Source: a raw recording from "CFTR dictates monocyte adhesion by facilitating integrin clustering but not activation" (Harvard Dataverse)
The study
The authors ask how the cystic fibrosis channel CFTR affects monocyte adhesion. In this assay, monocytes are filmed in a flow chamber with or without the chemokine CCL2 and with 0, 10 or 50 µM CFTR inhibitor.

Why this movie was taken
It is one of many fields recorded on three experiment days to compare these conditions; it was not picked for what it shows. This field has CCL2 and 10 µM inhibitor (compound and timing not recorded). The paper describes a coating of P-selectin and ICAM-1. The monocytes' source is not recorded for this assay; other folders use human blood monocytes. Single-panel greyscale transmitted light with DIC-like relief; nothing is fluorescent and integrins are not labelled. Dark bands at top or bottom appear to be channel walls. Flow runs right to left (inferred from motion); shear stress and time since flow began are unknown. 512 x 512 px, about 0.97 µm per pixel (inferred). 30 raw frames, 0.1 s apart (inferred), 0 to 2.9 s, fixed contrast, no registration. 'Adherence' names the assay, not each cell's behaviour. Cell density differs between fields, and one short field has no control beside it.

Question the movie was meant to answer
Over about 3 s of flow, which monocytes stay in place and which move, and how?

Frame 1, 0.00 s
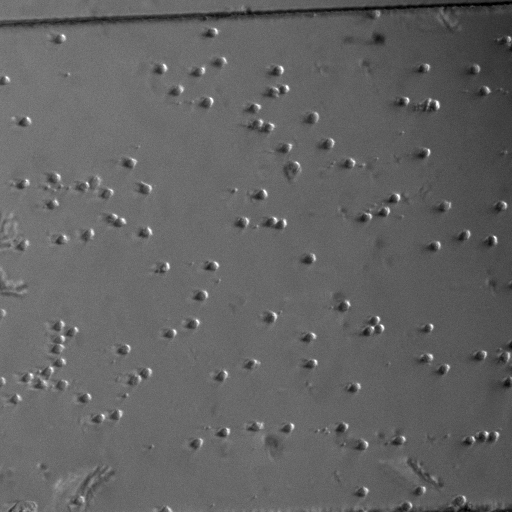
Monocytes lie on a P-selectin and ICAM-1 floor that stands in for inflamed vessel wall, while flow pushes them downstream, from right to left. From other work, PSGL-1 on the monocyte forms brief bonds with P-selectin that let the cell tether and roll. CCL2 then signals through CCR2 and Gi proteins to switch β2 integrins such as LFA-1 to a high-affinity state, and their grip on ICAM-1 stops the cell. CFTR is an anion channel. Its loss in monocytes was first linked to poor integrin activation (PMC8699441), while later work reports poor integrin clustering with activation intact (PMC13685610). Either would weaken adhesion; here 10 µM inhibitor tests whether blocking CFTR weakens arrest despite CCL2.

Roughly a hundred cells are at the surface, singly or in pairs and small clusters. Most are compact and rounded, about 11–14 µm across, so few have flattened as monocytes do when they spread after firm arrest. Several carry ragged material on their downstream side, possibly membrane projections or attached debris, and one cell in the upper channel is larger and teardrop-shaped. The clusters could reflect cells capturing one another from flow or simply crowding.

Being in focus near the floor does not prove adhesion: a rolling cell and an arrested one look alike in one frame. Displacement over the next 3 s will separate them, but integrin state and the inhibitor's effect cannot be read from this field alone.

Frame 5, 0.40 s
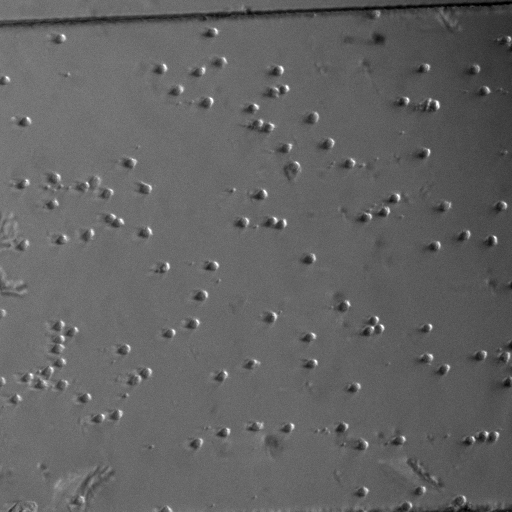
Nearly every monocyte holds its place against the flow over these 0.4 s, so its bonds to the floor carry the drag for at least this long. LFA-1 on ICAM-1 probably bears much of that load, though long-lived P-selectin bonds, or a pause between rolling steps, would look the same over such a short time.

A few cells creep downstream while close neighbours stay put. The clearest are a single monocyte in the upper middle of the channel and a touching pair nearer the downstream end, each advancing just under 2 µm, or roughly 4–5 µm/s; three other single cells creep about 1 µm. That slow pace could mean rolling or slipping bonds, with P-selectin–PSGL-1 links breaking at the rear as others form, but rotation is not resolved, and a small particle on the floor advances just as far. The pair keeps its spacing, so its two cells may be stuck together or simply moving at the same speed.

The stationary cells remain compact, so resistance to flow here does not require visible spreading.

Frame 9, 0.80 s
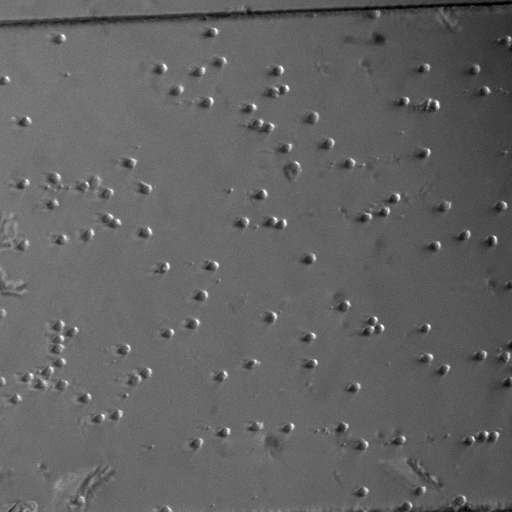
The same monocytes keep creeping while most others hold, so the split looks like a lasting difference in how cells grip the floor. The single upper-middle cell and the touching pair each advance another 2–3 µm, about 5–7 µm/s, somewhat faster than before, with no sign of release or arrest. Such slow motion fits continual turnover of P-selectin–PSGL-1 bonds, perhaps with a few weak integrin bonds adding drag.

Two other single cells, one in the lower left-centre and one just upstream of the three-cell cluster, slip about 1.5 µm, and another creeps in at the upstream edge. These too move a little faster than before, and so does a small drifting particle, which covers just over 2 µm. A rise shared with the particle suggests slightly stronger drag, and it means slow movement alone does not identify selectin rolling.

The majority have now resisted flow for 0.8 s. This makes a brief pause less likely for them and favours many bonds or LFA-1–ICAM-1 arrest, though it proves neither. Many cells therefore hold despite the inhibitor, but its effect still needs the matched control.

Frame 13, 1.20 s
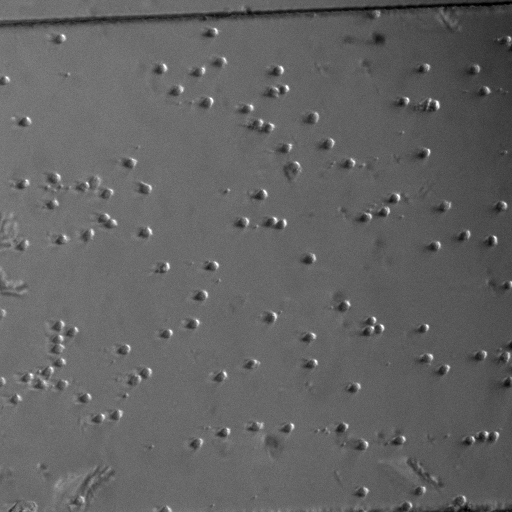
Most monocytes have now resisted the flow for 1.2 s, while the few mobile ones keep slipping without either stopping or breaking free. The single upper-middle cell advances about 3 µm and the touching pair 3–4 µm, about 7–10 µm/s. Both are quicker than in either earlier interval, most of all around 1.1 s, when the small particle and the other slippers also quicken. A shared rise in drag therefore explains the change better than P-selectin–PSGL-1 bonds failing in each cell separately.

The pair has travelled about 7–9 µm and has begun to turn in the plane of the floor, by roughly 10°, because its upstream cell gains about 1 µm on its partner. The two stay in contact and neither tips over the other, so they probably slide together or rotate individually, with the leading cell slightly better held or less exposed to flow.

The single cell upstream of the three-cell cluster moves about 2 µm, the one at the upstream edge nearly 4 µm and the lower left-centre cell just over 1 µm. Grip therefore varies even among mobile cells, which could reflect differing bond numbers or integrin activation.

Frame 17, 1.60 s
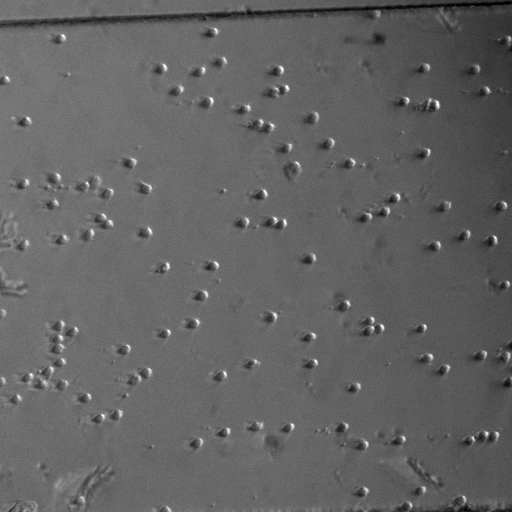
The mobile monocytes keep slipping without letting go, while most of the others have held against the flow for 1.6 s. The touching pair moves another 3–4 µm and the single upper-middle cell about 3 µm, roughly 7–10 µm/s, with little change from the last interval. The pair advances without a clear stop between 0.1 s steps and turns a further 5° or so in the plane of the floor, still without tipping. Two barely mobile cells, one in the crowded column near the downstream end and one below mid-channel, had crept 1–1.5 µm and now almost stop. They may be settling onto firmer bonds, though shifts this small could also be cells changing shape.

The cell at the upstream edge slips about 3 µm, and the one upstream of the three-cell cluster and the lower left-centre cell about 2 µm each. Within that cluster, the cell nearest the mid-channel moves about 2 µm and has now gone some 5 µm while its two neighbours hold, so contact with held cells does not guarantee anchorage. A small particle drifts nearly 4 µm, at a pace like the faster slipping cells, so weak nonspecific attachment remains an alternative to selectin rolling.

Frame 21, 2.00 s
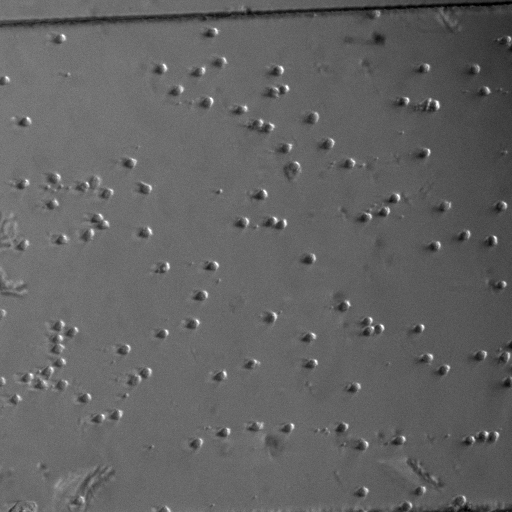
The monocytes remain split between a majority that have held for 2.0 s and the same few that slip, with no visible release. The touching pair advances 3–4 µm and the single upper-middle cell about 3 µm, roughly 7–10 µm/s. The upstream-edge cell moves nearly 4 µm, while the lower left-centre cell and the one upstream of the three-cell cluster advance about 2 µm, twice what they managed in the first 0.4 s. The small particle has doubled its pace as well. Random turnover of a few bonds would make each cell fluctuate on its own, so this common rise again points to drag increasing on all of them.

The three-cell cluster's member nearest the mid-channel shifts another 2 µm or so past two stationary neighbours. Any adhesion between these cells is too weak to stop it, and each cell's own bonds to the floor probably set its grip.

The pair has now travelled more than a cell diameter without tipping, which argues against rigid end-over-end rolling. Its axis has instead swung about 25° in the plane of the floor. CCL2 has not arrested these faster slipping cells within 2 s, but the inhibitor cannot be blamed without controls.

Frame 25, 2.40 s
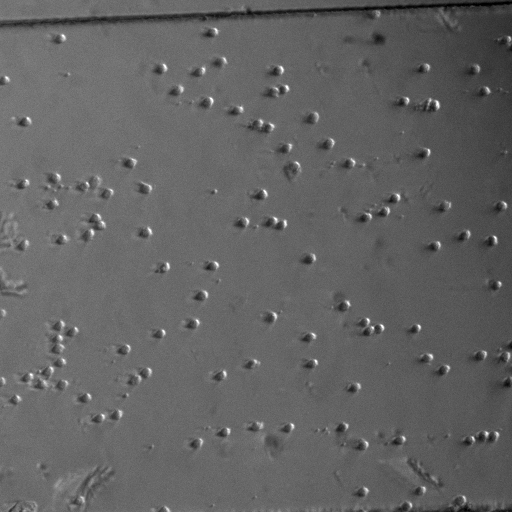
The monocytes stay divided into a held majority, now at 2.4 s, and the same few slipping cells, most of which reach their fastest pace so far. The upper-middle cell slips about 4 µm and the upstream-edge cell nearly 5 µm. The lower left-centre cell and the one upstream of the three-cell cluster cover 3–3.5 µm, and the cluster's mid-channel member slides nearly 3 µm past its still neighbours. The small drifting particle also quickens, to about 5 µm. A rise in drag felt by all of them is therefore more likely than bonds failing in each cell at once.

The touching pair departs from this pattern. Its downstream cell advances only about 2 µm while its upstream partner covers about 4 µm, so the pair's gradual pivot continues by about 5°. Probably the leading cell gripped the floor more firmly for a moment, through P-selectin–PSGL-1 or new LFA-1–ICAM-1 bonds, while contact between the two let the pair pivot. The difference is small, and it is not yet arrest. The cell in the crowded downstream column that had crept about 2 µm is now nearly still, even though drag appears to have risen.

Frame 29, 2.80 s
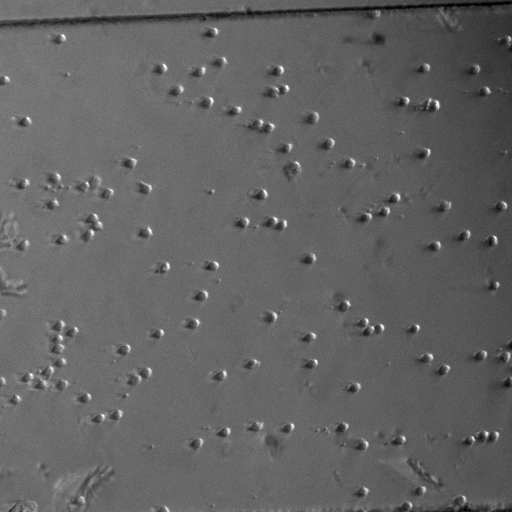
The majority of monocytes have now held against the flow for 2.8 s, and none of the followed slippers has arrested or let go. The touching pair again moves as a unit, both cells advancing about 3 µm with almost no further swing, so any firmer grip by its leading cell was brief. The pair is closing on a held neighbour, which may soon test whether contact slows it.

The upper-middle and upstream-edge cells slip only about 2 µm, and the other single mobile cells 1–2 µm. All are slower than in the last interval, as is the small particle, at about 3 µm. Such a shared slowdown points to a fall in drag more than to bonds strengthening separately in each cell. It is deepest near 2.5–2.6 s, and the slippers then pick up again. The column cell that had crept about 2 µm stays still throughout, so it may have settled.

A wide difference in grip therefore persists under the same CCL2 and inhibitor. It probably reflects LFA-1–ICAM-1 arrest beside weaker attachment, selectin-type or nonspecific, but neither rotation nor CFTR's role is resolved here.

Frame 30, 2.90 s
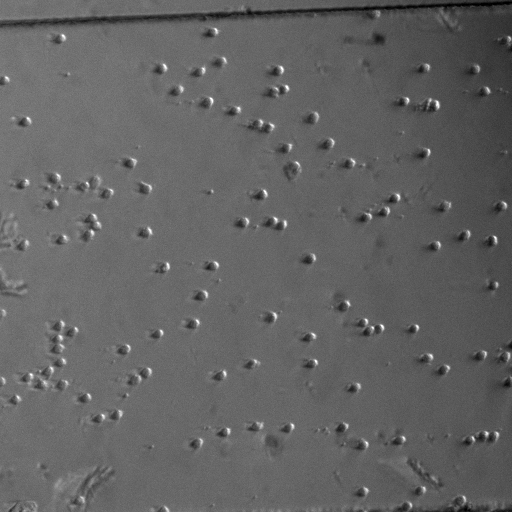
The monocytes end as they began: most have held through 2.9 s of flow while a few slip, and none lets go in this last 0.1 s. The touching pair moves just over 1 µm together, now right beside the held neighbour, which does not shift; whether they touch or the contact adds drag remains untested. The upper-middle cell slips about 0.5 µm, and the other mobile cells 0.4–0.7 µm. These steps match or exceed their average pace over the previous 0.4 s, so the slowdown has not continued.

The held cells probably have many bonds or LFA-1–ICAM-1 arrest, and the slippers weaker, rapidly renewed bonds. A small particle, which probably lacks such receptors, also drifts about 1 µm, so weak nonspecific sliding remains possible. Many cells thus resist flow under CCL2 and 10 µM inhibitor, but only matched controls could show whether blocking CFTR reduced their number.

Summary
Monocytes settle on a P-selectin and ICAM-1 floor while flow pushes them downstream. From other work, PSGL-1–P-selectin bonds support rolling, and CCL2 can activate LFA-1, which grips ICAM-1 and stops the cell. Roughly a hundred compact cells are at the surface at 0 s, and most hold through 2.9 s without spreading. About seven slip clearly: a touching pair, the upper-middle cell and four others. The upper-middle cell travels about 19 µm and the pair 20–24 µm; three slower slippers cover 11–14 µm, and a cell entering at the upstream edge moves at the faster pace. None of these arrests or breaks free.

The slippers and a small particle mostly speed up until about 2.2 s, slow sharply by 2.6 s and then pick up again, so shared changes in drag explain their pace better than random bond turnover in each cell. The pair pivots gradually from early on. Held cells probably have LFA-1 arrest or many bonds; the slippers' attachment is unresolved.

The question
Most monocytes stay in place: about nine in ten shift less than 1 µm. About seven move downstream by slow, continuous slipping at roughly 4–8 µm/s averaged over the movie. Comparing 0 s with 2.9 s shows this best; 0.8, 1.6 and 2.4 s show that the movement continues rather than coming from one jump. Three others creep only 1–3 µm: one in the crowded downstream column and one below mid-channel, which stop by about 2 s, and one cut by the lower edge, which starts to creep after about 1 s. The first two could be late arrests or changes of shape.

The movie answers who stays and who moves fairly clearly, but how they move only partly: rolling and sliding cannot be separated without visible rotation, and 3 s does not establish lasting arrest. It cannot show whether CFTR inhibition changed adhesion. Over 2.1 s in companion fields, about 1–8% of cells slipped more than 1 µm in three fields with CCL2 and 10 µM inhibitor (this one included), 11% in one with CCL2 alone and about half in two with neither. Holding thus goes with CCL2, and these few fields give no sign that the inhibitor frees cells, but cell density differs and single fields cannot settle it.

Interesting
1. Widely separated slippers and the small particle change speed together from one 0.1 s step to the next, roughly doubling or tripling between 0.4 s and 2.2 s, then slowing. Slippers in the fields with CCL2 alone or neither treatment fluctuate independently, as bond turnover would predict. Fluctuating flow during this recording is the likeliest cause; stage drift is unlikely because most cells stay fixed. Confidence is moderate. Inert beads and a flow sensor would test this, and receptor-blocking antibodies would show whether selectin bonds contribute.

2. The touching pair rotates in the plane of the floor by about 30°, mostly between 0.8 and 2.4 s, its upstream cell catching up with its partner. Unequal grip, with the cells in contact, could make the better-held cell a pivot; unequal drag could too. The rotation is fairly certain, the cause is not. Faster imaging with membrane dye and P-selectin or LFA-1 blockade would test it.

3. One cell of the three-cell cluster slides about 11 µm while its neighbours hold, so closeness does not guarantee shared anchorage. The movement is clear; a difference in integrin activation, or in clustering, which later work found impaired without CFTR (PMC13685610), is a guess. Reporter antibodies for active LFA-1, with contact-area imaging, could test it.

